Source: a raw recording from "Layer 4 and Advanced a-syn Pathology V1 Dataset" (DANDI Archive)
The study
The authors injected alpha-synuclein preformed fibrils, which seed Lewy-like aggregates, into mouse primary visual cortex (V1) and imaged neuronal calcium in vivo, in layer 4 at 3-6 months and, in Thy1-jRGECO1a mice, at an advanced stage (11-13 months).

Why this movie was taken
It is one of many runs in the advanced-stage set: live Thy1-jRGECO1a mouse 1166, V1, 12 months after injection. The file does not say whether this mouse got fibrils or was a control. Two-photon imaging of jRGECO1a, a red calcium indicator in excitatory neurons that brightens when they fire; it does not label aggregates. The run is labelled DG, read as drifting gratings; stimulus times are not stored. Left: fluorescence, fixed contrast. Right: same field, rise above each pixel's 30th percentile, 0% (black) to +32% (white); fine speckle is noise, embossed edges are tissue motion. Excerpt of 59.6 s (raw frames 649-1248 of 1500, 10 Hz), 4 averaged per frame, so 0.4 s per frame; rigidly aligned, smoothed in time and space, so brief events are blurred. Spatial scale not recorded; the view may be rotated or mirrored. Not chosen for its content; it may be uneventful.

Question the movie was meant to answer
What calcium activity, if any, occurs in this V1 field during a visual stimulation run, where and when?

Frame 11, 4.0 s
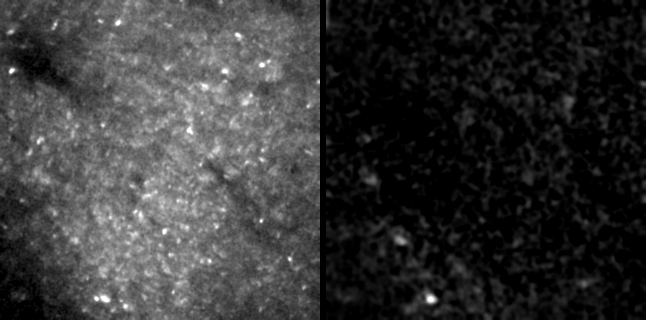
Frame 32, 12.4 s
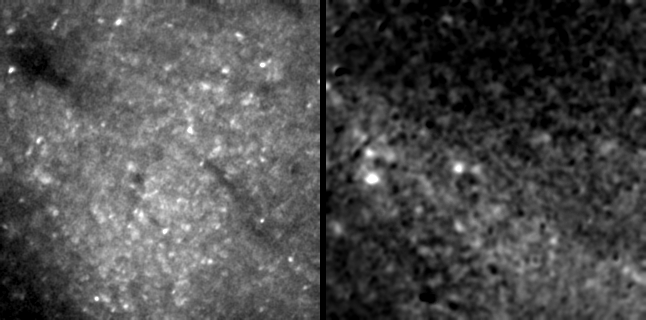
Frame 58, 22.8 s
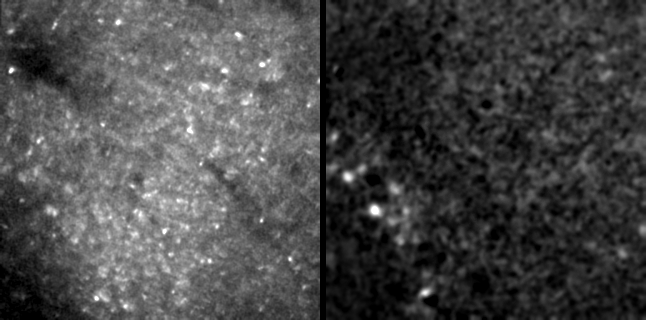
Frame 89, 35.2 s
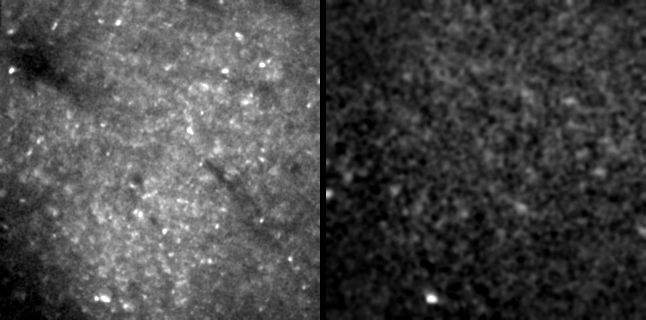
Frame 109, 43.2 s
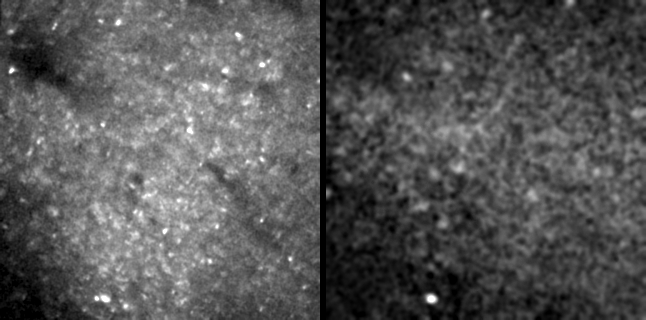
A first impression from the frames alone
Left-side sites may fire mainly in the troughs of the neuropil rhythm. Seen: many conspicuous local groups stand out while the general neuropil is low or only beginning to rise: 4.8, 13.6, 16.8, 22.0, 25.2, 28.8, 32.0, 37.2, 40.8 and 45.6 s, often near 4 s apart. In the kymograph the lower pair site rises near 0.8, 4.8, 9.2 and 13 s, roughly 2 s away from neuropil peaks, then moves to the peaks at 15.5, 19.5 and 47 s. Inference: a subset may respond to stimulus offset, to the other half of each trial, or after release from surround suppression; the switch from trough to peak could reflect a changed stimulus. A weaker reading is visibility bias, since spots stand out best against a dark background.

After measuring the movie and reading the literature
Left-side spots weakly favour one stimulus-cycle moment
In this one-minute clip of mouse visual cortex, the background brightens every 4 seconds, and 16 of 33 brightenings of small left-side spots begin 1.2 to 1.6 seconds after a background peak, a preference that is only borderline once the choice of time window and shared bursts are allowed for.

Two tests that the claim needs fail or cannot be run. First, the preferred window was chosen from the data: after correction the left clustering is p = 0.041 for single onsets but p = 0.138 when simultaneous onsets count once. Second, alignment to the stimulus and the full 1500-frame run are unavailable, since stimulus times are not stored and only 600 raw frames were supplied.

What is seen: the field brightens every 3.95 s. All four other grating-labelled movies share this period and the one spontaneous run shows little of it, so it is probably stimulus-driven (inference). Lateral motion and additive light are unlikely causes; axial motion is untested.

Nine of the reader's ten frames do fall at low or rising neuropil, but spots are easiest to see then, and counting all left spots shows no trough excess. Timing the onsets, 16 of 33 on the left begin 1.2-1.6 s after the neuropil peak, against 7 of 33 elsewhere (Fisher p = 0.038; p = 0.14 with a wider window). These come from 12 of 23 active left sites, and only 3 sites do so twice. They occur in 9 of 15 cycles, 14 of 22 onsets in the first half and 2 of 11 in the second. The other 17 left onsets are elsewhere in the cycle, so sites firing mainly in troughs is too strong.

The moment is not an empty trough. Left neuropil, with active sites masked, has a small bump there (p = 0.018), larger relative to its main peak than upper right, though the bump itself does not differ reliably (9 of 15 cycles, p = 0.19). Two response epochs per stimulus cycle fit best, at about 45%; chance and shared bursts come next, at about 35%. Offset, rebound and surround release are untested.

Could processing have produced it? Ring subtraction did not: 11 of 16 onsets cluster without it, and injected transients are found equally at all phases. Averaging four frames and smoothing over neighbours blur onset by about one 0.4 s bin but should not favour a phase (inference). The per-pixel baseline display exaggerates dark-phase contrast. The excerpt of 15 cycles could have: the first half carries the effect.

It does not repeat in the same mouse's second run (11 of 55) and is at best borderline in one other mouse (53 of 188). The nearest opened paper, PMC4537103, already shows two response epochs to a grating flash in mouse V1. Only a tentative left weighting is left as new. Treatment is unknown, so nothing here concerns fibrils.

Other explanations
1. Chance and a few shared bursts (about 35%). For: 33 onsets, 25 distinct frames, corrected p = 0.138, 5 sites in one burst, second run negative. Against: onsets in 9 of 15 cycles, cluster survives dropping the burst without window correction.
2. Visibility bias as the whole explanation (about 10%; as a contributor to the reader's impression, likely). For: display peak/SD is 6.0-6.6 at most low-neuropil phases and 4.9-5.1 near the peak. Against: injected transients are recovered at 61-80% at every phase (25% amplitude) and onsets still cluster. Weaker 15% transients are recovered only 11-29% of the time, so weak events are mostly unseen.
3. Processing artefact (about 5%). Against subtraction: 11 of 16 onsets cluster with none, and 80 quiet left sites gave 4 events in all. Averaging is covered in the full report.
4. Tissue motion (about 5%): lateral residuals at most 0.36 px, uncorrelated with brightness; axial motion untested.
5. Offset, rebound or release from surround suppression: versions of the best explanation, untested. Fibril pathology: untestable, treatment unknown.

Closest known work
Nearest opened: PMC4537103 (passages). In awake mouse V1 a brief grating flash gives an early response and a late reactivation starting hundreds of ms later and lasting about 2 s, by patch clamp and Fura-2 imaging. Same: two response epochs to one stimulus. Differs: brief flashes, known times, no spatial grouping.
PMC5519560 (passages): V1 neuropil responses to gratings are strong and more reliable than those of neighbouring cells; subtraction weight 0.8 gave falsely delayed cell peaks. Differs: no off-peak group in the passages read. Its warning applies to weight 1 here, but weight 0 gives the same cluster.
PMC10849505 (passages): some V1 cells are called gray responsive, and timed activity occurs in gray periods. Differs: trained sequences of 250 ms gratings.
PMC6181368 (passages): Thy1-jRGECO1a half-decay 110-180 ms; responses follow 1 Hz gratings. So the sensor can separate epochs 1.6 s apart.
PMC8643497 (passages): fibril-seeded mice show stronger whisking responses in S1. Differs: other area, no stimulus cycle.
Left as new: only a tentative left-side weighting of the second epoch in one clip.

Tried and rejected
One-vector circular test, all main-movie sites: null (R = 0.15, p = 0.56). Two-peak test, all sites: R = 0.33, p = 0.022; left only p = 0.057 events, 0.034 frames. Per-site locking, 31 of 100 sites at p<0.01: preferred phases mostly just around or after the neuropil peak, possibly subtraction residue. Regression subtraction: weaker, p = 0.11-0.13. Early/late change: p = 0.06. A control step in a check crashed on an empty list and was redone in a check. Best-pair correction, area borders, ring size and weight, and paired left/right neuropil tests were added in a check. Sign-flipped traces gave 12 events against 66 in the main movie, so some detected onsets may be noise; in the 13-month 1161 movie flipped events outnumbered real ones (56 against 22), making it uninformative. Not possible: full 1500-frame run, stimulus times, treatment.

